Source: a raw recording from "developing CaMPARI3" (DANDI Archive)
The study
CaMPARI is a fluorescent calcium sensor that violet light converts permanently from green to red while calcium is high. Its fluorescence also dims reversibly on binding calcium, opposite in sign to GCaMP. The authors expressed CaMPARI1 and candidate variants in mice with viral vectors and compared them by two-photon imaging of living visual cortex.

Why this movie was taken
It is one of many recordings in that comparison. Mouse phpV15-3 expresses CaMPARI1 variant 15 after retro-orbital injection of a PHP.N-capsid virus. Visual cortex, 100 µm deep by the recording's name, 950 nm, recorded during visual stimulation (type and timing not stored). Left: fluorescence, darker when calcium rises. Right: same area, fall below each pixel's 85th percentile in the clip, in noise units, white for dimming. 150 frames, 0.4 s apart, 0-59.6 s of clip time; each averages 12 raw frames. This is a smoothed 172x172 px crop of a 512x512 field, placed in space and time to include the clearest local dip in the authors' traces, so not a random sample. Motion and bleaching are uncorrected; flickering mottle is noise, and movement, bleaching, stray light or vessel shadows can also show. Scale not recorded; no structure is labelled.

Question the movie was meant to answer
Does the variant's fluorescence change during the recording, and if so where, when and how reversibly?

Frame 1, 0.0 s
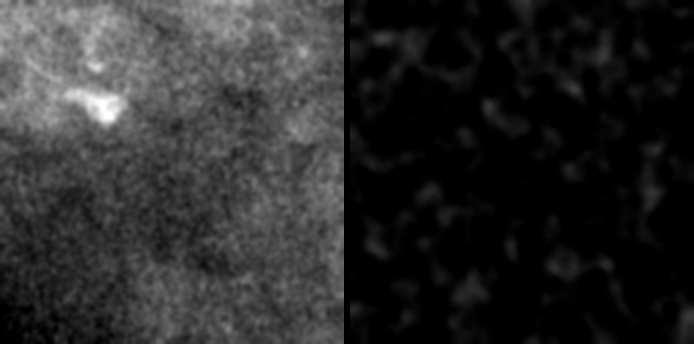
This is the superficial visual cortex of a living mouse, about 100 µm down, where layer 1 gives way to the first layer 2 neurons. In other work, PHP.N capsids cross from blood to brain and favour neurons, so most of the sensor probably sits in somata, dendrites and axons.

CaMPARI joins a circularly permuted, photoconvertible EosFP to calmodulin and a calmodulin-binding peptide. When spikes or synaptic input open calcium channels, calcium-loaded calmodulin grips the peptide and shifts the chromophore toward a dimmer state. Pumps and exchangers then clear the calcium, and brightness should return. An active neuron should therefore darken and recover, and visual stimulation tests whether variant 15 does this visibly.

At present the tissue shows no clear calcium response. One compact, irregular structure far outshines its surroundings and extends a thin process, so it may be a strongly expressing cell or thick dendrite, though its identity is unproven and autofluorescence is possible. Around it lies diffuse fluorescence, probably neuropil whose fine processes are unresolved. The darker tissue below could reflect weaker expression or a vessel's shadow, and static darkness alone does not mean high calcium. The dimming map holds only weak, scattered patches at noise level, none outlining a cell.

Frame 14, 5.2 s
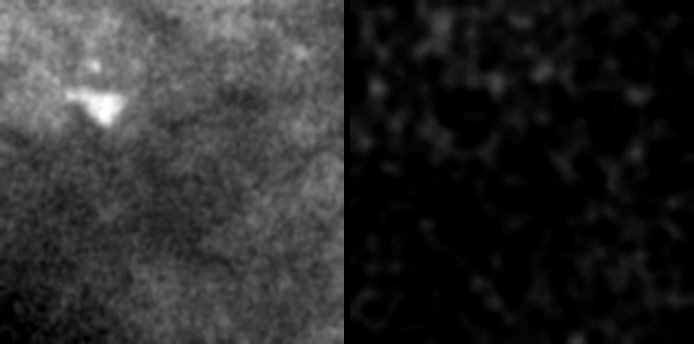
The neuropil shows no convincing calcium response. Its fluorescence sits near its high level by 3.6 to 4.4 s, when the dimming map is almost empty, then slips by about 3% at 5.2 s, with faint patches returning mainly across the brighter upper tissue. A spiking neuron should darken as a soma or a connected dendrite. These patches outline neither, and are about as weak as those at the start. A broad, weak synaptic drive to many unresolved processes could look like this, but so could noise or a small shift in focus.

Focus shift gains some support from a fine diagonal neurite beyond the side process: it is distinct at 3.6 s and hard to see at 5.2 s. The body itself keeps the broad, triangular outline it already had at 3.6 s, so any movement is small; pulse, breathing or a body movement could nudge the tissue a little in depth. The body does not yet dim with its surroundings, so nothing indicates calcium entry there, whether it is a neuron or not.

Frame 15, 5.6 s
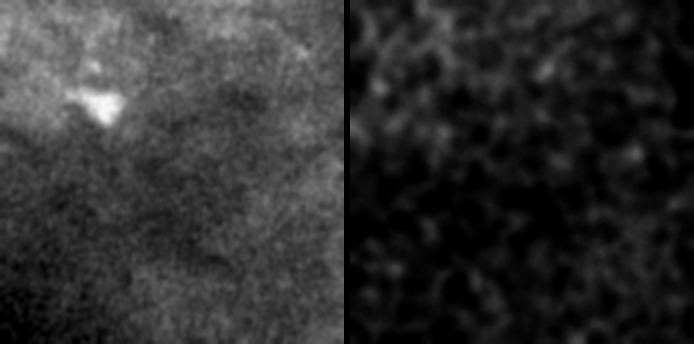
The neuropil grows dimmer, continuing the slip that began at 5.2 s. Weak dimming now forms a mesh across much of the field, strongest in the brighter upper tissue and also present at lower right. If calcium caused this, many dendrites and axons would have to receive weak input together, as arousal or a visual stimulus can produce in cortex. But no soma or connected dendrite emerges, and a slight change in depth or excitation could lower fluorescence this broadly, so the cause remains open.

The bright structure now joins in. Its body has lost about 5% since 4.4 s, with its core dimming later and less than the upper neuropil, while its side process dims more than either. A loss shared by bright and dim tissue alike gives no sign of calcium entering this structure in particular. It keeps its triangular shape, so a large depth change is not obvious, although a thin process would be the first to slip out of focus. A few small dimming spots persist from 5.2 s; they might be individual processes, but they are too faint and brief to count as responses.

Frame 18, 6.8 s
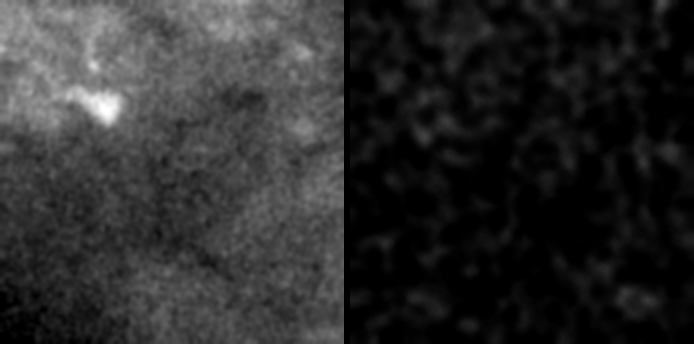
The neuropil and the bright structure dim together to about 6.0 s, then begin to recover together. The field falls by about 5% in little more than a second but has regained only a third of that by 6.8 s, so the return is slower than the fall. A reversible loss of this kind cannot be bleaching or permanent photoconversion. Calcium binding and release after brief, widespread synaptic input is possible, but a shared optical cause fits better: the structure's body, core included, loses about what its brightness would predict from the tissue around it. Its side process loses more, the body's outline narrows at the trough and the thin thread above becomes distinct, which suggests that the tissue also shifted slightly in depth. A change in light absorption by blood could contribute.

Two patches are more cell-like. An elongated one in the upper neuropil at 6.0 s fades quickly. A faint ring at lower right holds at 6.4 and 6.8 s; it might be cytoplasm around a sensor-poor nucleus, but no matching soma is visible and it remains near noise.

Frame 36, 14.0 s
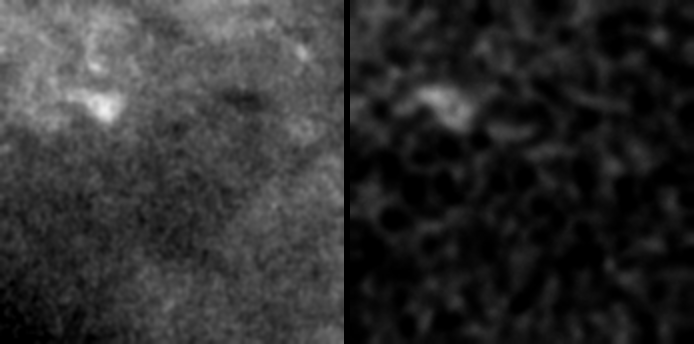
The bright structure now dims beyond its surroundings for the first time, which makes it the best candidate so far for a calcium response. The tissue had returned almost to its brightest by 10.8 s, so the earlier slip reversed. A second field-wide slip reached its low near 12.4 s, and the structure lost only its share. From 13.2 s, however, it kept falling while the neuropil paused, and by 13.6 to 14.0 s the map reproduces the joined outline of body and side process. If this is a neuron or thick dendrite, calcium entering through voltage-gated channels during spiking could have filled the connected compartment and pushed the sensor into its dim state.

Sideways drift should darken mainly one edge, so it fits poorly. A depth shift remains plausible: the thread above looks broader and more curved, and the neuropil slips weakly again at 14.0 s. But the shared loss is now too small to account for the structure's fall. Recovery without a change of shape would favour calcium.

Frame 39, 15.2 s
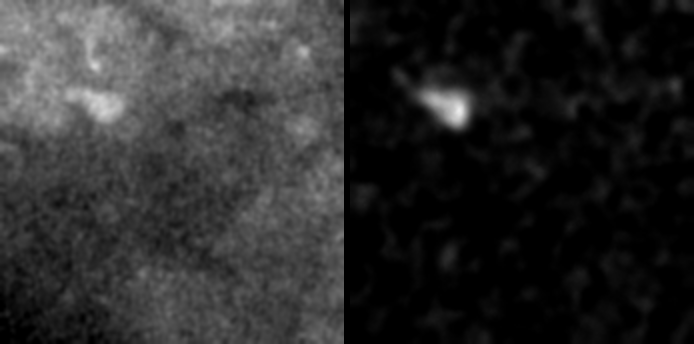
The bright structure now behaves like an active cell or thick dendrite with raised calcium: it keeps dimming while the tissue around it recovers. Its dimming grows from 14.0 to 14.8 s and holds in the body at 15.2 s, at least 15% below its level near 11 s, as the neuropil brightens and the rest of the map goes nearly black. A shared loss of excitation, bleaching or whole-field depth change should not single out one object like this. The thread just above is thin and distinct again and dims no more than the field, which weakens the depth-shift explanation I left open at 14.0 s, though a small local displacement remains possible.

The dimming fills the body and side process, with a faint streak extending outward along the course of the fine diagonal neurite, which may share the calcium rise or may have slipped out of focus. The process reaches its lowest at 14.4 s and is already brightening at 15.2 s, while the body has only levelled off, so the strongest dimming moves into the body. Faster calcium clearance in the thinner process could do this, but movement could too. A build-up over one to two seconds would suit repeated spiking or slow sensor binding; a slower astrocyte signal is also possible.

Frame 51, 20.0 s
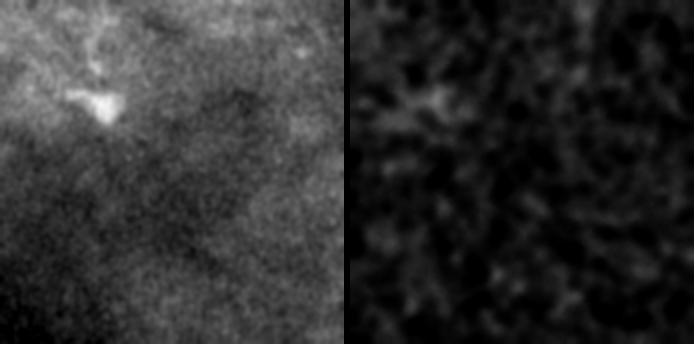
The bright structure recovers most of its brightness, so the dip is reversible and best fits calcium entering and then being cleared. About two thirds of the loss is regained by 16.8 s. A weak remnant then persists, deepens a little near 18.0 s while the neuropil is close to its bright level, and is still faintly present at 19.2 s. Bleaching or permanent photoconversion could not reverse this way. Pumps and exchangers probably lowered calcium, letting the sensor's calmodulin release its peptide and the chromophore brighten. Sensor unbinding may set much of the pace: purified CaMPARI1 releases calcium with a half-time near 2.4 s (PMC6202339), although this variant's rate is unknown. A main dip of roughly three seconds suits a spike burst in a neuron or dendrite, but does not identify the cell.

By 20.0 s another weak mesh spreads through the neuropil, and the structure fades again before it has fully recovered. Its dimming is strongest near the junction of body and process and exceeds that of the field, so a second calcium rise may be starting. The thread above also curves, much as at 14.0 s, so movement remains possible.

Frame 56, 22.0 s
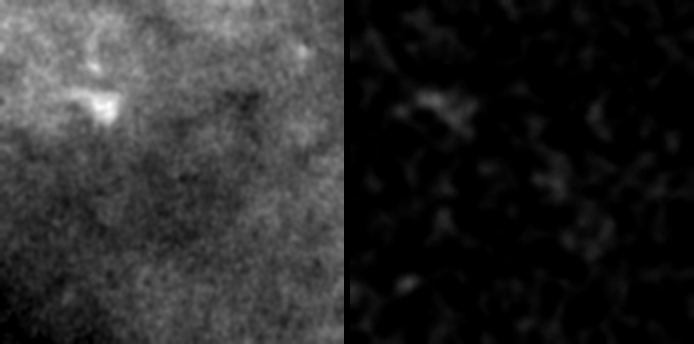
The bright structure undergoes a second, weaker calcium rise, starting before the first had fully cleared. At 20.4 s dimming is centred on its upper part, and by 20.8 to 21.2 s it fills the side process and body as one connected shape while the neuropil mesh thins. Beyond the shared slip, the body loses less than a tenth of its fluorescence.

The body stays visibly brighter than during the first dip, so less sensor is probably calcium-bound, as fewer spikes or weaker input would produce. From 21.2 to 22.0 s the body brightens only about as much as its surroundings, so its own calcium signal has scarcely eased. The side process lags further, and a joined trace follows both at 22.0 s while the neuropil is nearly quiet. Continued weak spiking or slow sensor unbinding could hold the dip, but movement may add to it, because the body narrows and the thread above changes shape. The repeat strengthens the case for activity without proving it; a link to the stimulus remains untestable here.

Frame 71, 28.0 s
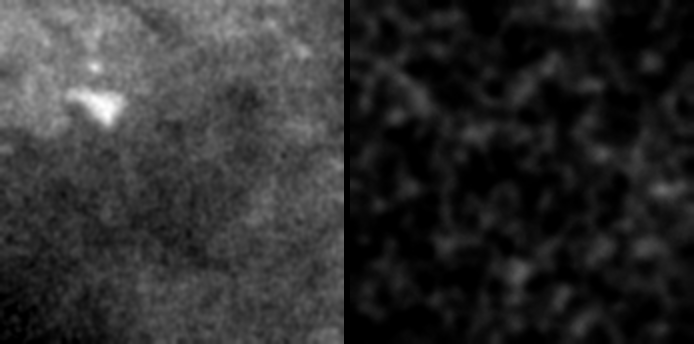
The bright structure completes its second recovery, so both dips have now reversed. The side process is back by 23.2 s and the body by 24.0 s, after which both stay bright for about three seconds. This fits calcium being cleared and the sensor returning to its bright state. Since the process, which lagged at 22.0 s, finishes first, slower clearance there becomes less convincing.

The neuropil is also near its brightest from 23.6 to 26.8 s. Weak patches return by 27.2 s and become a field-wide mesh at 28.0 s. The structure's body fades by about 5%, no more than its share of this loss, while its process fades more. A diagonal streak marks the fine neurite beyond the process, which is sinking from view. Shared weak input, a depth change or blood-related light absorption could each lower the field, but the fading neurite favours depth.

Similar slips appeared near 6, 12 and 20 s, hinting at a rhythm of about six to eight seconds. Repeated stimulation or slow vessel oscillation might produce it, but four loosely timed slips cannot establish one. The structure dimmed soon after the slips near 12 and 20 s, but not after the first.

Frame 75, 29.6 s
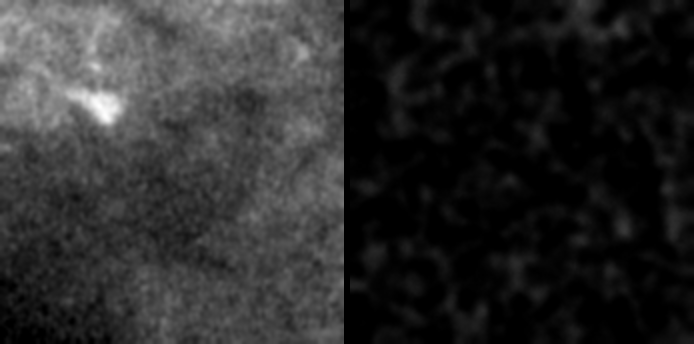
The neuropil recovers only slowly from its latest slip, and the bright structure does not produce a third response. By 29.6 s the field has regained about a third of its loss and the mesh has thinned, not vanished. Falling calcium after weak shared input would fit, but so would a partial return in depth: the structure's body turns from triangular to rounder and the spot above it lengthens into a thread.

The body stays about 5% below its bright level throughout, matching its surroundings, so neither the slip nor the change of shape adds any dimming of its own. The diagonal neurite nearly disappears at 28.4 s and is distinct again by 29.6 s. It can therefore fade without a response in the structure, presumably by leaving the focal plane. Since the structure dimmed within about a second of the slips near 12 and 20 s but not after this one, a fixed link between slip and response looks less likely.

One compact patch at the upper tissue border outlasts the mesh, fading only by 29.6 s. It might be a single active process, but no matching cell is visible.

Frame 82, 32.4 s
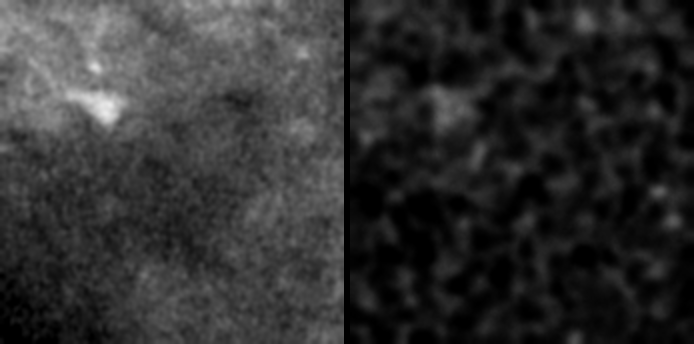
The bright structure may be starting a third calcium rise, this time within a field-wide slip. The neuropil reaches one of its brightest states at 31.2 s, then dims abruptly between 31.6 and 32.0 s. By 32.4 s dimming fills the structure's body and stands above the surrounding mesh, but the side process is not clearly included. Spikes arriving with broad synaptic input could produce this, but so could a shared fluorescence loss that is easier to detect in a bright object. If the body stays dim after the neuropil recovers, as at 15.2 s, calcium becomes the better explanation.

The thread above has already shortened to a spot, and a fine diagonal neurite has appeared beyond the side process by 31.2 to 31.6 s, while the map is quiet. That movement alone did not darken the body. A short streak below the body persists from 32.0 s and may be a separate process. This slip follows the last by only about four seconds, so the seven-to-eight-second rhythm I suggested looks doubtful.

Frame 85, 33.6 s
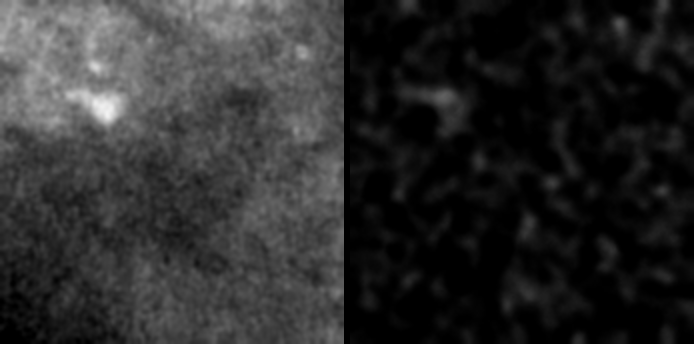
The bright structure partly passes the test I set at 32.4 s: its dimming outlasts the neuropil's, so a third, weak calcium rise is now more likely. By 33.6 s the neuropil has regained nearly half of its loss, whereas the structure, relative to that tissue, has hardly recovered, and a connected trace remains on its side process and body. A shared loss of excitation should have eased everywhere together.

The dimming also changes place. It fills the body at 32.4 s, peaks where body and process join by 32.8 to 33.2 s, then extends along the process as the lower body recovers. Calcium clearing faster from the body could do this. But the body becomes rounder and the diagonal neurite fades over the same interval, so a small shift that mainly darkens the upper edge fits about as well.

The short streak below holds until 33.2 s, then shrinks to a faint spot. It may be a separate process clearing its own calcium, but no matching bright neurite confirms it.

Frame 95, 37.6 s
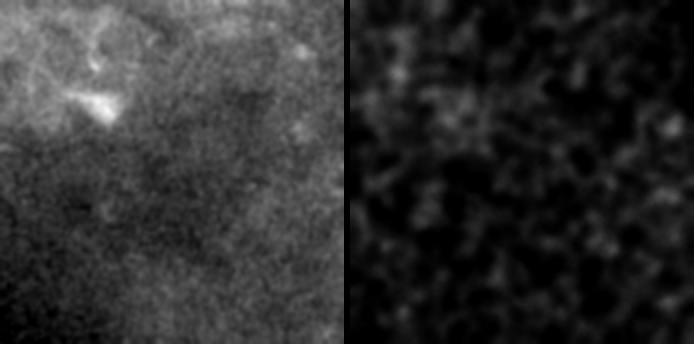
The bright structure completes its third recovery. Its trace fades at 34.4 s and has vanished by 35.6 s, as expected if calcium is pumped out and the sensor returns to its bright state. The last dimming lies on the body and its junction with the process, not along the process, so my suggestion at 33.6 s that the body clears calcium faster now looks wrong.

From 35.6 to 36.4 s the whole tissue reaches one of its brightest states, with the map almost empty, so neither bleaching nor photoconversion has caused much lasting loss so far. The body turns triangular by 36.4 s without dimming.

Another field-wide slip begins faintly at 36.8 s and is clear by 37.6 s. The body now loses about half as much again as its share of this slip would explain, although its dimming still blends into the mesh, so a fourth calcium rise may be starting. The strongest spot lies on the diagonal neurite, which had reappeared by 36 s and is fading again. Movement could explain that spot, and the thread above now curves.

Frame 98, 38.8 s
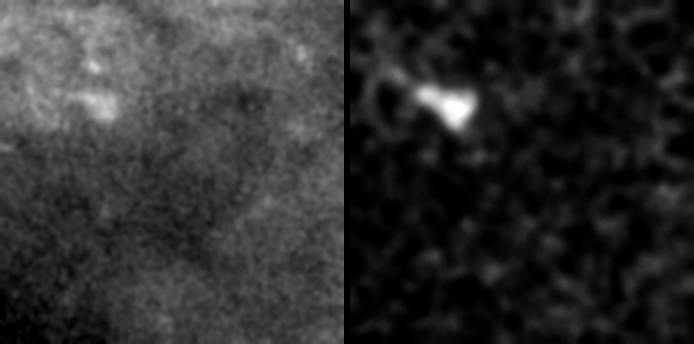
The bright structure now undergoes its clearest calcium rise since the dip near 15 s, its fourth in all. Its body and side process emerge from the mesh as one joined outline at 38.0 s, then dim strongly together at each step to 38.8 s, saturating the map across the body, while the neuropil stays level at the low point of its slip. The body is now about 18% below its brightness at 36 s, of which the slip accounts for only a small part. Spikes repeatedly opening voltage-gated channels in a neuron or thick dendrite could load the sensor this way over about a second, with slow calcium binding adding to the build-up. The body also loses its sharp triangular shape, but the thread above stays bright and dims little more than the field, so movement alone explains this poorly.

A faint streak runs outward from the process along the diagonal neurite, which has lost well over half of its contrast. That neurite may share the calcium rise, but it faded at least as much near 28 s without any response in the structure, so it could simply be slipping out of focus. Recovery has not begun.

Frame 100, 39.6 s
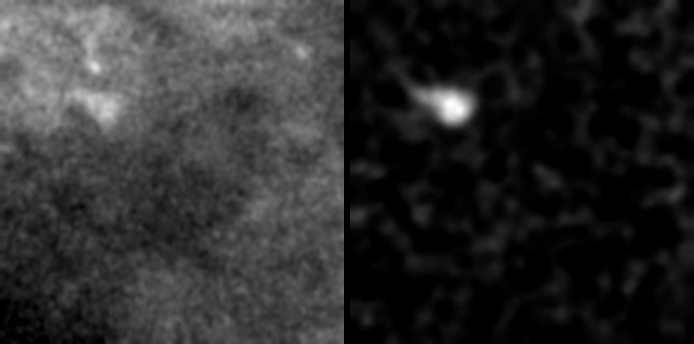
The bright structure passes the peak of its fourth calcium rise and begins to recover, with the side process leading. Both are at their lowest at 38.8 to 39.2 s. By 39.6 s the process has regained about a fifth of its loss and the body about a tenth, leaving a rounder, smaller patch of dimming. In other neurons, thin dendrites often clear calcium faster than somata because they have more membrane, and so more pumps, per volume, so the same may apply here. The process also led after the dip at 15 s. However, it lagged behind the body for a time in the second dip, and the body regains its triangular shape now, so movement could also shape this order.

The surrounding mesh thins, and the thread above stays bright without dimming, so the dip remains selective. The faint streak beyond the process now joins its tip continuously, in place of the separate spot at 38.8 s. That modestly strengthens the idea of a connected neurite sharing the calcium rise, although it is close to noise and the same neurite can fade by movement alone.

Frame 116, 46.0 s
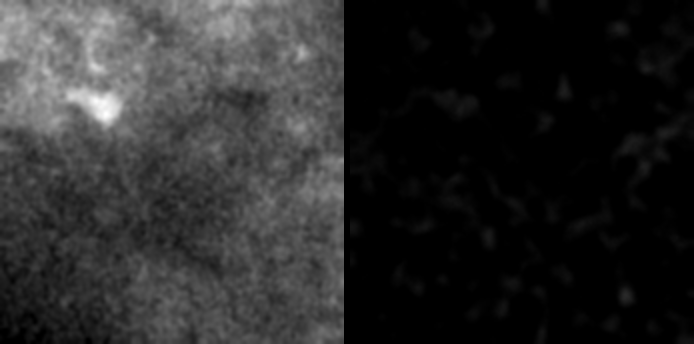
The bright structure recovers slowly from its fourth calcium rise, as expected if calcium is pumped out and the sensor's calmodulin only gradually lets go of its peptide. About half of the loss is regained by 40.8 s. Body and side process then stay on a plateau, still about 10% below rest, until 42.4 s, with the joined outline visible. They brighten further after 44.4 s and remain a few percent short at 46.0 s, when a faint trace still follows the body and its junction with the process. The overall course is close to the release rate measured for purified CaMPARI1, 0.29 per second (PMC6202339), although this variant's rate is unknown. The plateau suggests that a little further spiking may have kept some sensor bound.

Movement blurs the later part. The neuropil slips again near 43.6 to 44.0 s, and at 44.8 s the residual dimming stretches from the junction toward the thread above, as a small displacement of that upper edge could produce. By 46.0 s the thread curves again and the neuropil is nearly quiet. The steady return argues against much lasting bleaching or photoconversion.

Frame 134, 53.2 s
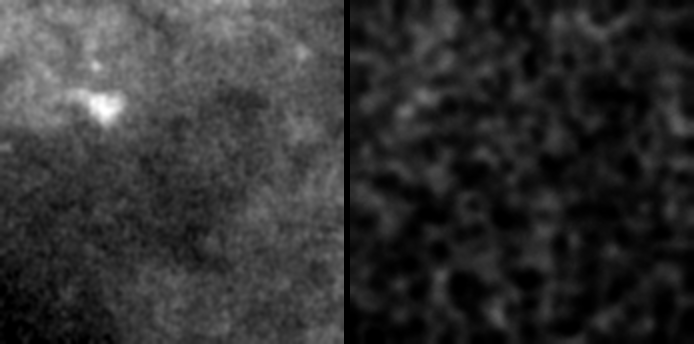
The bright structure comes fully to rest after its fourth calcium rise. The faint trace at 46.0 s is gone by 47.2 s, so body and process have taken about eight seconds from the peak to recover, and both are bright again through 52.0 s apart from a small dip shared with the field at 48.4 s. Their return to an earlier high level shows that repeated dimming has left no clear lasting loss from bleaching or photoconversion.

The neuropil slips weakly at 48.4 s, leaves patches in the darker tissue at 49.6 s, and is nearly quiet by 52.0 s. By 53.2 s dimming has spread across almost the whole field, more strongly than at 48.4 s. The structure's body fades too, by about 6%, roughly its share of the loss. Shared synaptic input or a whole-field loss of excitation could cause this, but depth shift is again likely, because the diagonal neurite and side process fade together, the process far more than its brightness predicts. Two stronger spots lie at the process and just beyond it. They might be local dendritic calcium, but this is not a fifth response.

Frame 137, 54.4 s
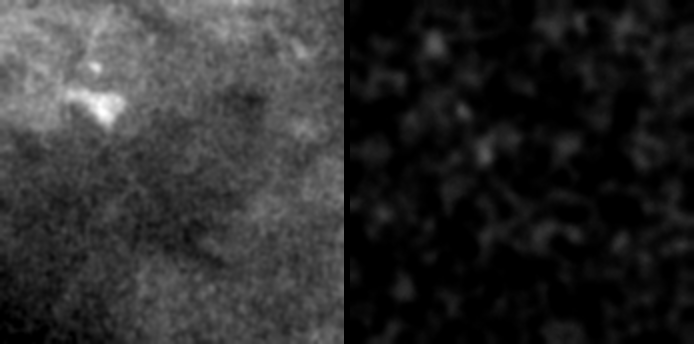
The neuropil begins to recover from its broad slip, and the bright structure does not develop a fifth calcium response. The field stays low at 53.6 s, then regains about two fifths of its loss by 54.4 s as the mesh thins, again in a way that bleaching or photoconversion could not produce. Calcium clearing after weak shared input could do this, but a return in depth fits at least as well, because the side process sharpens and brightens strongly and the body turns from rounded to triangular. The body itself brightens only slightly, so it now lags a little behind its surroundings.

The two spots at the process and just beyond it persist to 53.6 s, then fade with the mesh without spreading into the body. That weakens the local dendritic calcium I considered at 53.2 s, though a brief, weak event remains possible.

Three small spots outlast the mesh. The one on the body's lower flank probably reflects its narrowing. The others, above the structure and in the darker tissue below it, might be separate processes, but no matching bright neurite supports this.

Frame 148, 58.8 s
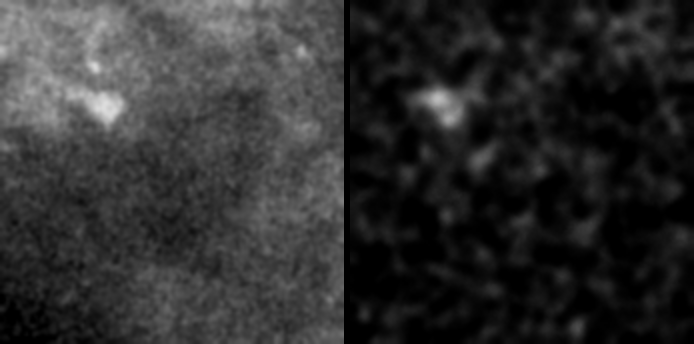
The bright structure undergoes a weak fifth calcium rise, then a much stronger surge before the first has fully cleared. At 55.2 s it shows only a faint patch near its junction, and the neuropil has stopped recovering partway from the last slip. Dimming then fills the joined outline of body and side process by 56.8 to 57.2 s, while the neuropil slowly brightens. By 58.0 s the body has eased, as if calcium were being cleared, but the process has not, and a short arm of dimming reaches out on the opposite side. By 58.8 s body and process dim strongly and the body is visibly darker. A few spikes followed by a stronger burst could load the sensor in these two steps.

The neuropil falls again at 58.8 s, so some shared loss or movement contributes, but the structure dims far more and the thread above stays bright. A short streak reappears below the body, near the spot seen at 54.4 s; this makes a separate process there slightly more plausible. Recovery from the surge has not begun, so its reversibility is still untested.

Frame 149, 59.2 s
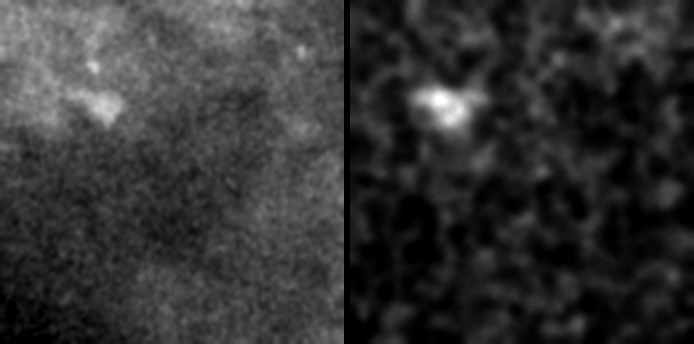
The bright structure's calcium is probably still rising, and the surge seen at 58.8 s deepens. Dimming intensifies through the body and side process together in 0.4 s and peaks near their junction, while both visibly lose fluorescence. Continued spiking, with voltage-gated channels admitting calcium faster than pumps remove it, would drive more sensor into its dim state; slow binding could add to the build-up.

Movement explains this step poorly, because the body keeps its outline and the spot above it stays bright and in place. The neuropil, however, is falling in one of its deepest slips. That shared loss should account for roughly a third of the body's fall since 58.4 s; the rest is its own.

Dimming also strengthens in the short arm on the side of the body opposite the process. This may be a second neurite sharing the calcium rise, but no bright process clearly matches it. The streak below neither grows nor fades relative to its surroundings as the body dims further, so it probably does not belong to the same compartment. The diagonal neurite keeps most of its contrast this time, unlike in the fourth dip. Recovery has not begun.

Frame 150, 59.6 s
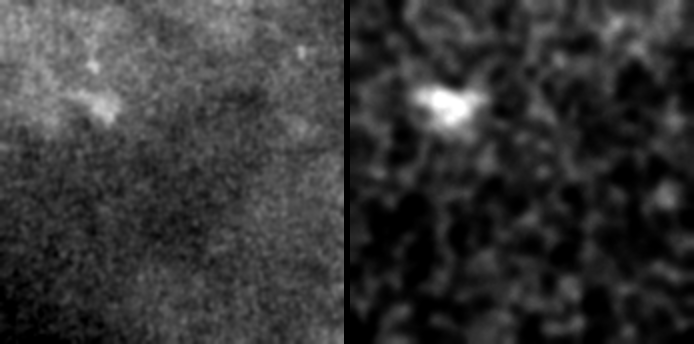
The bright structure's calcium probably rises further as the clip ends, still without any sign of recovery. Dimming deepens through the joined body and side process and now saturates the map across their junction, so the true peak is hidden. The body loses a little more fluorescence, while the spot above stays bright and in place. The neuropil reaches its lowest level of the clip, so part of this last step is shared, but the structure's loss far exceeds its share and no large shift is visible. Continued spiking could be admitting calcium faster than pumps remove it, with slow sensor binding adding to the build-up.

The short arm opposite the process strengthens along with the body. That makes a second neurite sharing the calcium rise more plausible, though a small shift of the body's upper edge could contribute. The diagonal neurite beyond the process does not fade now, which weakens the idea that it belongs to the same calcium compartment.

Variant 15 therefore reports repeated, selective dimming in one probable neuron or dendrite. Its first four dips reversed within seconds, though the first only mostly before the second began, and the fifth reversed only partly. This surge's reversibility remains unknown, as does any link to the stimulus.

